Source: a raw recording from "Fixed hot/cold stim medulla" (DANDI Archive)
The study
Live larval zebrafish are imaged by two-photon microscopy while the water flowing past them is warmed and cooled, to ask how medulla neurons represent hot and cold.

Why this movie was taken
It is one of many; planes were recorded one after another, each during its own run of the same roughly 18 min sequence, to sample neurons across the hindbrain. This is plane index 9 of fish 90 (5 days old, nac -/-; Elavl3-H2B:GCaMP6s), aimed at the medulla; neighbouring regions may be included. The indicator is in neuronal nuclei: each small spot is a nucleus, brighter when its neuron is active. One grey panel, 171 frames, 0-1068 s, each a 6.3 s average of 15 raw frames, so fast events are blurred; 0.893 µm per pixel; smoothed, fixed contrast, no motion or bleaching correction; focus may drift. Approximate temperatures: start 24.8 °C; 18.6 by 77 s; 25.3 by 103 s; stepwise to 34 by 215-224 s; about 32.5 at 251-320 s; cooling to 18.4 by 413 s; about 25 at 541-625 s; about 32.5 at 660-733 s; 25.7 by 806 s; about 18 at 920-970 s; 28.7 by 1005 s; 25.2 by 1050 s; 30.5 at the end.

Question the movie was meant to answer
Do nuclei in this plane change brightness with water temperature, and if so which ones, when, and during warming, cooling or steady periods?

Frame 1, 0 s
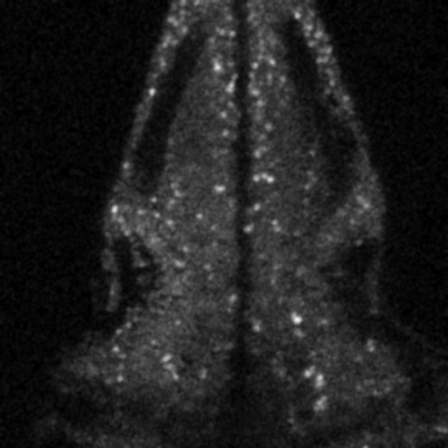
This is the hindbrain of a five-day-old zebrafish, with the two halves flanking the dark midline and probably tapering toward the spinal cord. Histone-tethered GCaMP6s sits in neuronal nuclei, so the cell-poor lateral bands are probably neuropil, where axons and dendrites meet. When a neuron fires, calcium enters and spreads into its nucleus, and the signal rises and decays over seconds, which suits slow thermal responses better than single spikes.

In larval zebrafish, trigeminal and other somatosensory neurons are known to carry water temperature into the hindbrain, where some neurons follow the temperature level and others its rate of change, helping select swims and turns. The warm and cold swings ahead should separate these types: a level-coding cell should stay active through a plateau, while a change-coding cell should fade. Movement-related neurons could also vary with temperature because the fish swims differently.

Now, in water near 24.8 °C, a scattered minority of nuclei stand out along the midline, in the lateral strips and in small clusters at the broad end, above a dim majority. These may be tonically active neurons, or simply cells with more indicator or better focus; one frame cannot tell. No thermal response can be assigned yet.

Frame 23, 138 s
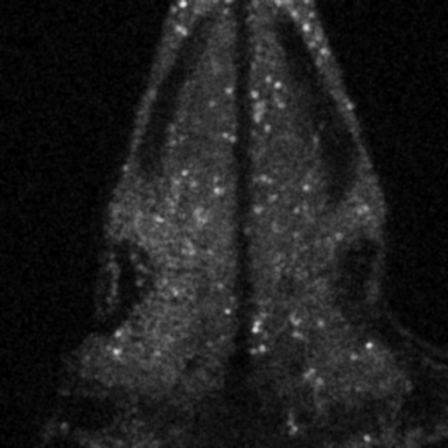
As the water cools to about 18.6 °C, neurons in the lateral hindbrain become more active, making them the first candidates for a cold response. Nuclei at the medial edge of the lateral cavity on one side brighten by 44-69 s and are mostly dim by 94 s, though one is bright again at 113 s. By 69 s, near the coldest point, more nuclei stand out in both wings of the broad end. A tight cluster at one wing's edge follows: one nucleus is already bright from 50 s, its neighbours join at about 82-88 s, just after the minimum, and all are fading by 106-113 s, near 25 °C.

Since the cluster begins before any substantial rewarming, cold drive with a short lag is likelier than a response to rewarming, and slow nuclear calcium clearance would prolong it. Movement or spontaneous firing could also explain such one-sided events; a repeat at the next cooling would test this.

Nuclei beside the midline toward the narrow end also brighten at about 69-94 s and subside by 106 s, so a cold-linked rise is more plausible than steady tonic activity. A focus shift could contribute, and probably explains much of the lateral strips' loss of bright nuclei.

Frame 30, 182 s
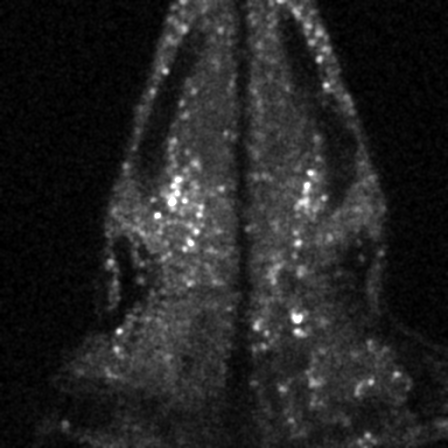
As the water warms from about 24 °C to 30.8 °C by 161 s, neurons on both sides of the hindbrain become strongly active, giving the first good candidates for a warm response. Between 151 and 163 s, matching groups midway along the two halves go from dim to the brightest in the plane. They stay bright through 182 s as neighbours join, more on one side. By then the water has stopped warming and is slipping back toward 29 °C, so persistence over about 20 s favours sustained firing and leans away from a pure warming-rate code. Slow decay of nuclear calcium could carry part of it, and swimming or arousal evoked by heat could also drive both sides.

The abrupt onset needs caution: over the same gap, nuclei beside the midline toward the narrow end disappear. A tilt or focus shift probably contributes. A small cluster beside the midline at the broad end, on the less active side, also vanishes at 157-163 s and flares at 175-188 s; it was equally bright in steady water at 0-25 s, so its firing need not be thermal. The warm plateau and second warming should test the candidates.

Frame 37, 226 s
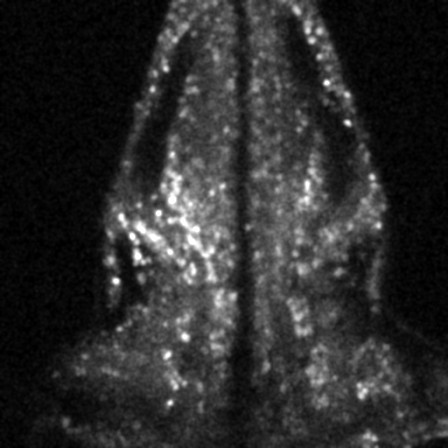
At the hottest point of the stimulus, near 34 °C, the hindbrain response spreads from a restricted set of neurons to a much broader population. The paired mid-hindbrain groups stay bright through 214 s, about a minute after they appeared, although the water slipped back to about 28.8 °C by 194 s before warming again. Holding their signal through that dip fits sustained warm drive and argues against a pure warming-rate code. A few nuclei beside one lateral cavity then brighten at 214-220 s. By 226 s oblique bands running from that cavity toward the midline are intensely bright, with weaker, patchier increases on the other side and near the midline at the broad end.

This late, steep recruitment could reflect a higher heat threshold, since 30.8 °C recruited the paired groups but not the bands, or a struggle or swim bout engaging motor and arousal circuits. Nuclei look streaked and crowded at 226 s, so movement or a focus shift probably exaggerates the change. Because neurons near a lateral cavity also brightened during cooling, that region may not be cold-specific, though I cannot confirm these are the same cells.

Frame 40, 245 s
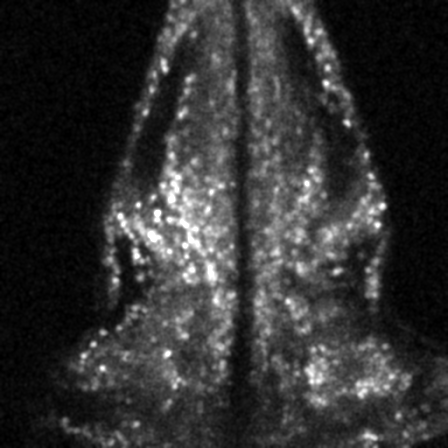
As the water eases from about 34 °C to the 32.5 °C plateau, the recruited hindbrain neurons stay active. The oblique bands and paired mid-hindbrain groups remain bright for the whole 19 s, longer than nuclear GCaMP6s would usually take to fade substantially after one brief burst, so these cells are probably still firing. Continued activity after warming has stopped argues against a pure warming-rate code. It favours a response to heat level, or a slowly decaying state of arousal or repeated swimming.

By 232 s many streaked nuclei resolve into separate spots while the bands stay bright, so motion alone did not create the 226 s response. The bands are still stronger on one side, which could be real lateralisation or a tilted plane.

At the broad end, clusters in one wing brighten further by 245 s and nuclei emerge along the other wing's edge, perhaps late recruitment. Nuclei beside the midline there sharpen and blur between frames, so focus shifts probably contribute.

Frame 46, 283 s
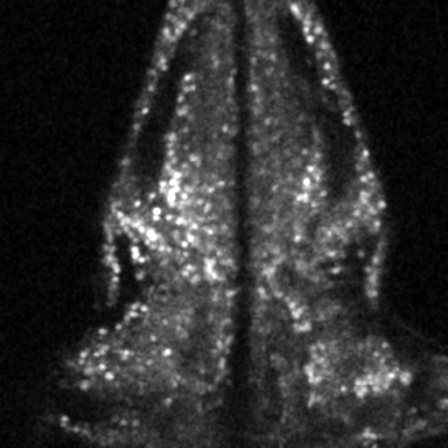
While the water holds near 32.5 °C, the heat-recruited population begins to divide into neurons that stay active and neurons that adapt. Along the oblique bands on the more active side, nuclei toward the midline peak around 245-251 s and then dim gradually through 283 s, as does the diffuse signal across the midline. Nuclei near the lateral cavity and in the paired mid-hindbrain groups stay bright. The bands I treated as one population are therefore probably mixed.

With temperature steady, the persistent cells remain candidates for coding warm level. The fading cells could be adapting, responding to the earlier peak, or following waning arousal or swimming. Their slow decline exceeds the usual nuclear GCaMP decay after one burst, so firing probably tapers rather than stops abruptly.

The persistence of sharp neighbouring nuclei argues against uniform bleaching or defocus. Near the midline at the broad end, however, nuclei sharpen and blur between frames, so a local tilt may contribute. Wing clusters there remain bright, favouring sustained activity or high expression.

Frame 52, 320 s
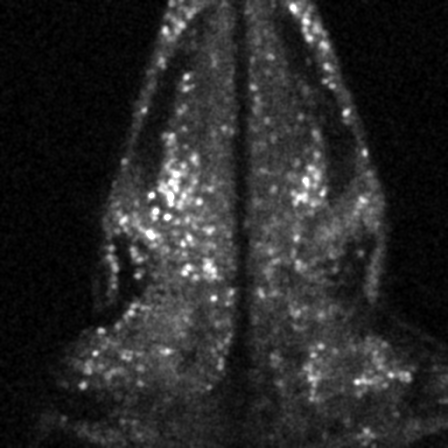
With the water still near 32.5 °C, the paired mid-hindbrain neurons stay active while the oblique bands keep losing activity, which strengthens the split between persistent and adapting cells. The paired groups have now been bright for over 150 s, including more than a minute of steady warmth, so they are this plane's best candidates for coding warm level, although lasting arousal could also sustain them.

At 302 s nuclei streak and signal rises toward the midline on the more active side, then mostly subsides by 320 s. The fish probably moved; a swim-related burst may have added to the displacement, but the two cannot be separated. A few nuclei between that side's paired group and its oblique band are brighter from 308 s and remain so, possibly late recruitment.

Frames at 295 and 320 s, before and after the movement, look similar in depth, and the band is weaker in the later one. The broad-end cluster beside the midline fades and partly returns, which fits changing focus better than silencing.

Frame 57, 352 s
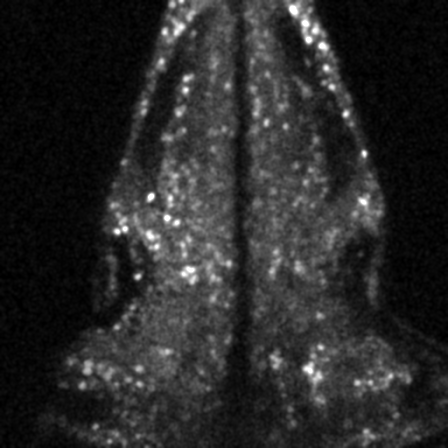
As the water cools from about 32.5 °C to near 28 °C, the heat-recruited hindbrain neurons stay active at first and then begin to quieten, without a clear second bout. On the more active side the oblique band changes little from 308 to 339 s: a couple of nuclei at its medial end become brighter at 327-339 s, while most of the bright ones hold their level. The brightest part of the band is then lower at 346-352 s. The opposite band mainly declines. The later drop is probably real, since 333 and 352 s look alike in depth, and it fits waning heat or arousal drive. The few brightening nuclei are too few, and the plane too unsteady, to call a response to the start of cooling.

The paired mid-hindbrain groups dim at 333 s, return by 339-346 s and dim again at 352 s, each time as nuclei beside the midline toward the narrow end sharpen. Bilateral loss and recovery within seconds fits a focus shift better than silencing. The groups therefore probably remain active into early cooling, but their abrupt appearance at 163 s, with the opposite midline change, may also have been largely focus, weakening my warm-level claim.

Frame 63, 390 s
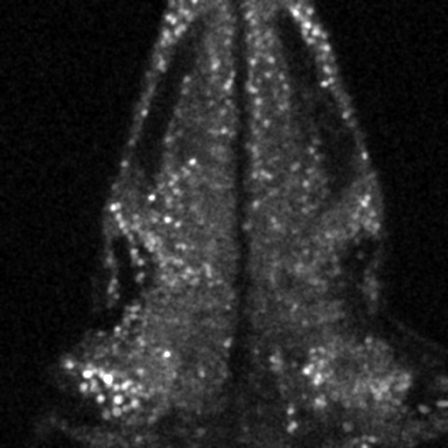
As the water cools steeply toward 18 °C, heat-recruited neurons in the oblique bands quieten while a cluster in one wing at the broad end becomes strongly active. The band on the more active side is still bright at 358 s and weaker by 383-390 s. Because the planes at 352 and 377 s look similar, the lower diffuse signal at 377 s probably reflects waning firing as heat drive is lost.

The wing cluster begins to strengthen at about 351-364 s, when the water is still near 26-28 °C, and includes the brightest nuclei in the plane at 390 s. Most nuclei in this row stayed dark during the first cooling, although the water then reached 18.6 °C; those that stood out then lay along the wing's edge. The row therefore probably responds to cooling out of the heat rather than to cold itself, although changing focus could have added nuclei or hidden them earlier. Cells beside that side's lateral cavity also emerge from 377 s.

The paired mid-hindbrain groups flare at 364-371 s, then are dim from 377 s as midline nuclei sharpen. Focus again confounds this change, so it cannot be read as warm cells switching off.

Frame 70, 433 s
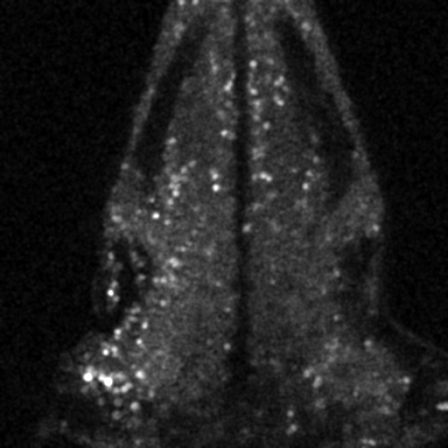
As the water reaches about 18.4 °C near 413 s and stays cold, the wing population on the more active side divides into cells that hold their signal and cells that adapt, while the rest of the heat-recruited band quietens. The wing's two brightest nuclei persist through 433 s, although cells around them dim from about 415 s. Since the temperature is now nearly constant, the dimming cells are probably adapting or were driven by the fall in temperature. The persistent pair may be held by cold itself, but wing cells were also bright in the warm, so tonic firing or high expression remains possible. Nuclei at the wing's edge, where a cluster lit up during the first cold, brighten again at 414-433 s.

In the oblique band, diffuse signal falls and a few separate nuclei remain, consistent with loss of heat drive. A nucleus in the outer wall of that side's lateral cavity brightens at 396 s, dips at 427 s and is bright again at 433 s, perhaps intermittent firing.

Between 402 and 433 s both lateral strips lose their bright nuclei while new ones appear near the midline, so the focal plane is probably drifting. Strip nuclei also faded during the first cooling; cold-linked focus drift could explain both, though cold suppression is not excluded.

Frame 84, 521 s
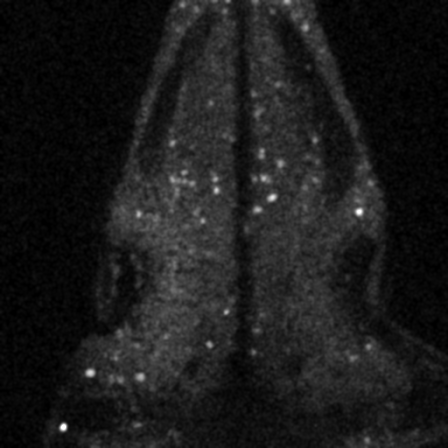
As the water stays near 18.2 °C until about 497 s and then rewarms, neurons in the more active wing lose activity in two stages. The dense cluster thins to about four bright nuclei by 465 s although the temperature is steady, so most of its cells probably adapt or respond to cooling out of the heat. The remaining four hold through the cold and weaken only from 502 to 521 s, once warming begins, with one of the former brightest pair nearly lost. That timing makes them candidates for cold-level drive, and fixed high expression alone becomes less likely.

Focus drift accounts for part of this: midline nuclei toward the narrow end disappear progressively and tissue outlines at the broad end change. The late fading is more convincing, because single nuclei beside the midline and near the opposite cavity remain visible from 490 to 521 s. A small group in the oblique band also persists to 509 s and then fades, perhaps from ending activity or local tilt.

Those landmark nuclei emerge by 477-490 s, as does one bright cell beyond the wing. The water was still cold and steady then, so warming cannot have triggered them; late cold-driven firing or newly reached focus remain possible.

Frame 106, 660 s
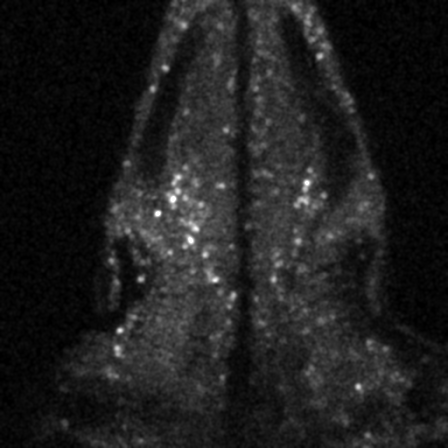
As the water rewarms from the steady period near 25 °C to about 32.5 °C, the paired mid-hindbrain neurons become active again, so the warm response repeats. A few are faintly visible by 616 s, before warming, probably through focus drift. They brighten by 635 s and strongly by 660 s on both sides, with a chain of nuclei running toward the midline, denser on the more active side. Nuclei beside the midline toward the narrow end stay visible from 616 to 635 s, so this early rise is unlikely to be only a focus shift, which partly restores my weakened warm-response claim. They fade by 660 s, so focus may exaggerate the later increase. Warming rate, warm level and heat-evoked swimming remain possible drivers until the plateau.

The last bright nuclei in the more active wing fade by about 546 s, as rewarming to 25 °C finishes, consistent with lost cold drive, though landmark nuclei change too. A small group beside that side's lateral cavity flickers between 559 and 622 s and is lost by 635 s; repeated activity without a temperature change suggests spontaneous or movement-related firing, or a passing focus shift.

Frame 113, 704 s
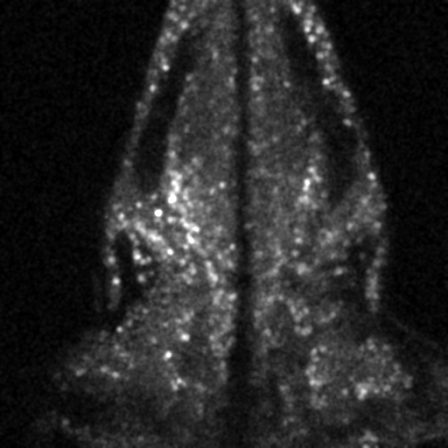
With the water steady near 32.5 °C, the paired mid-hindbrain neurons stay active while the oblique band on the more active side is recruited again. The paired groups hold most of their signal for 44 s, weakening somewhat on the less active side by 704 s. This repeats their persistence on the first warm plateau and favours a warm-level or lasting arousal signal over a pure warming-rate code.

The band near the lateral cavity is faint at 660 s, builds from 678 to 697 s and is strongest at 704 s, extending toward the midline; its opposite counterpart rises weakly. This delayed build-up could reflect slow integration of heat, or growing arousal or swimming. It corrects my 226 s suggestion: recruitment does not require near-noxious heat.

Focus drift probably adds to the rise, since wing clusters and lateral-strip nuclei also emerge, yet a bright nucleus beside the band stays sharp throughout. A small cluster beside the midline at the broad end, on the less active side, flares at 691 s and fades by 704 s, perhaps from transient firing.

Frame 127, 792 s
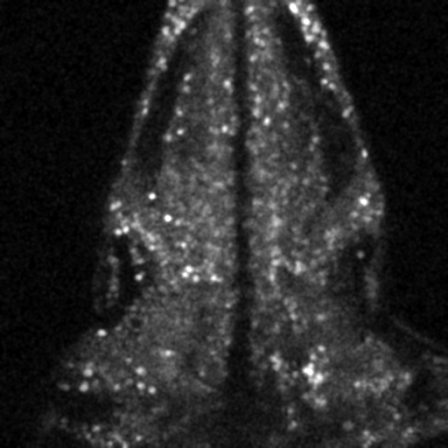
As the water cools from about 32.5 °C toward 25.7 °C, the oblique-band neurons quieten before the paired mid-hindbrain neurons, while neurons in the more active wing switch on. The stronger band stays high through 735-748 s, then its diffuse signal and some of its nuclei dim by 760-779 s, while the paired groups remain bright on both sides. The band probably loses heat or arousal drive early, whereas the paired cells keep firing into cooling, which argues against a pure warming-rate code for them.

The paired groups are almost absent at 792 s, but midline nuclei toward the narrow end sharpen together with that loss. A similar dip at 748 s reversed by 760 s, so focus probably contributes and a switch-off temperature cannot be read.

The wing's row of nuclei brightens from about 754 s and is clear at 785-792 s, more weakly than in the earlier steep cooling. Since the water is still near 27 °C, cooling out of the heat is a better explanation than cold. A cluster in the opposite wing also brightens at 792 s. Two nuclei beside the stronger paired group persist, as does a small cluster at the medial end of its band, distinct from 748 s; they may be less temperature-dependent, or newly in focus.

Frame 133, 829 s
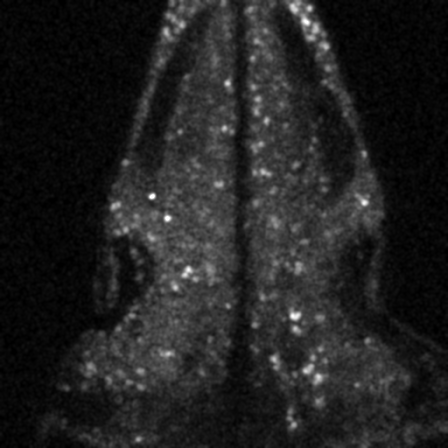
As the water levels off, drifting only slowly below 25.7 °C, the oblique-band neurons lose most of their remaining activity. Diffuse signal and nuclei in the stronger band fade gradually from 798 to 829 s, most likely as heat or arousal drive wanes. The paired mid-hindbrain groups also fail to recover, unlike after their brief dip at 748 s; this makes real quietening more plausible. The two bright nuclei beside the stronger group hold steady, arguing against bleaching or a plane-wide focus loss, and favouring tonic firing or high expression over temperature coding. The wing row that lit up during cooling starts to fade, as expected if it follows falling temperature.

On the less active side, a few nuclei between the band and the broad-end cluster brighten from 817 s and are strong by 823-829 s. Nuclei at this site also flared in the first seconds, during warming near 182 s and on the warm plateau at 691 s, so intermittent firing unrelated to temperature, or passing focus, is likelier than a cooling response. The cluster I flagged at 792 s weakens somewhat, so its cooling response is not supported so far.

Focus drift remains a rival explanation: lateral-strip nuclei fade while new midline nuclei sharpen, as in the previous cooling.

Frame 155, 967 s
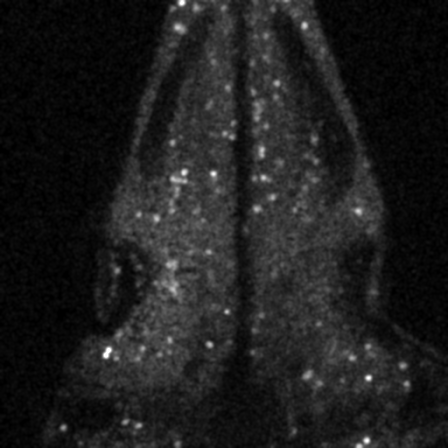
As the water cools steeply after 866 s to about 18 °C and stays there, neurons on the more active side respond to cold in two ways. Between 898 and 924 s, nuclei in the lateral cavity's wall, along its medial edge and toward the wing brighten strongly. The brightest medial-edge nucleus lies where one lit up in the first cooling, so it is very probably the same cell responding again. Most fade through 942-967 s although the water stays cold, so they may adapt or signal cooling itself; a swim bout could also drive them. A bright pair at the wing's edge, where nuclei were active in both earlier cold phases, rises from about 904 s and holds its signal, which favours cold-level drive. The wing row that dominated after cooling from heat stays dark in equally cold water, so it probably needs the preceding heat, unless it now lies out of plane.

The onset coincides with strip nuclei fading and a chain of nuclei emerging near the paired groups, so focus drift probably contributes. The fading is more convincing, because that chain and midline nuclei persist to 967 s.

The two steady nuclei I called probably tonic are dimmed or lost by 898 s, so that reading is unsafe. The opposite side's nuclei, strong at 829 s, fade by 873 s, before much cooling, which again speaks against a cooling response.

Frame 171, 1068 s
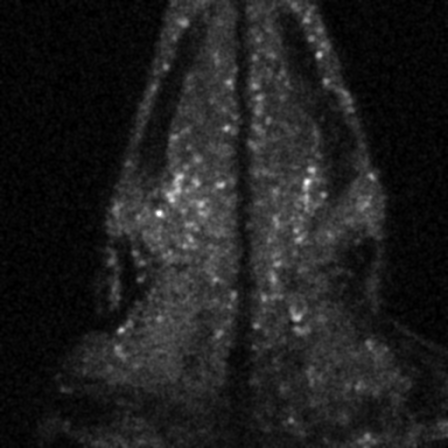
As the water jumps from about 18 °C to 28.7 °C, the hindbrain loses its cold-phase activity within tens of seconds. The medial cells beside the lateral cavity fade by 986 s and the wing-edge pair by 999 s, fitting withdrawal of cold drive. One cell beyond that wing is bright by 974 s, when the water has barely begun to warm, and nearly gone by 1018-1024 s. The same site lit up late in the previous cold, so the cell marks the end of cold or early rewarming, or enters focus then; it is not a clean warming-rate candidate.

The paired mid-hindbrain neurons rise slightly from 1005 s and jump at 1024-1030 s, just after the water has held near 29 °C. They then weaken gradually as it cools to 25.2 °C, and brighten a little at 1068 s as it reaches 30.5 °C. This fits a warm-level signal with a lag. However, the jump comes with displacement of the tissue: strip and midline nuclei emerge together with the groups and the cavity walls change outline, so returning focus probably accounts for much of it.

The oblique band stays quiet, perhaps because this warming is too brief or stays below the roughly 32 °C at which it was recruited earlier. Bright wing-edge nuclei at 1018 s, in warm water, leave cold specificity unproven.

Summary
Hindbrain neurons receive temperature signals, probably by way of trigeminal and other somatosensory inputs, and nuclear GCaMP6s reports their firing over seconds. During the first warming, paired groups midway along the hindbrain became active by 157-163 s and held through a brief dip to 28.8 °C. Near 34 °C, oblique bands from the lateral cavities joined them at 214-226 s. On the warm plateau the paired groups persisted while the medial bands faded from about 251 s. As the water cooled from heat, a row of wing neurons switched on from about 351 s, near 28 °C, and peaked around 390-415 s. Most of the row faded while the water stayed at 18 °C; about four cells lasted until rewarming began near 497 s. The second warming repeated the order: paired groups at 635-660 s, band at 678-704 s, with the band dimming first by 760-779 s. The wing row returned more weakly at 785-804 s, as the water cooled only to about 26 °C. The last cold phase activated cavity-edge and wing-edge neurons at 898-924 s, at the sites active in the first cold, but not the wing row. During the brief final warming the paired groups returned at 1024-1030 s, without the band. Focus changed throughout, often along with temperature.

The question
The movie largely answers yes: some nuclei change with temperature. Paired groups and bands are bright in both warm periods and dim at 25 °C and in the cold. Two neighbouring planes of the same fish (indices 6 and 7), recorded in separate runs, show the same timing, so focus alone cannot explain it. Plane 11 shows the bands clearly and the paired groups more weakly. The paired groups outlast warming and survive a dip, so pure warming-rate coding is unlikely; a lagging warm-level signal fits best. The best candidates for cold are the cavity-edge nuclei and a wing-edge pair: each wing-edge cold response recurs at one site in all three cold phases, and the cavity edge responds in all three in planes 6 and 7, most clearly in the first and third here. The wing row tracks cooling out of heat rather than cold. Focus remains a confound for individual cells: in the cold this plane comes to resemble plane 7 more, and by the end plane 11. Swimming and arousal remain unexcluded.

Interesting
1. The oblique bands join tens of seconds after the paired groups and quiet first, in this plane and its neighbours. They could integrate heat slowly, have a threshold between about 31 and 32.5 °C, or reflect arousal or swimming. I am confident of the order and unsure of the cause. Recording tail movements during warm steps of different heights and lengths, with volumetric imaging, would separate these.

2. The paired groups and the wing look stronger on one side here, but are nearly symmetric in planes 6 and 7. A tilted or differently sampled plane is therefore a better explanation than lateralised processing or uneven water flow. Levelling the plane and comparing many fish would test it.

3. The wing row fires as the water cools from about 32 °C, even when it stops near 26 °C, yet is nearly silent when the water cools from 25 to 18 °C. Planes 6 and 7 agree on both sides of the brain. These cells might signal relief from heat, or a fall large enough or long enough; a history of heat could also change their excitability. I am fairly confident of the pattern and unsure of the cause. Cooling steps of equal size and speed from several starting temperatures, with cells tracked in three dimensions, would decide between them.

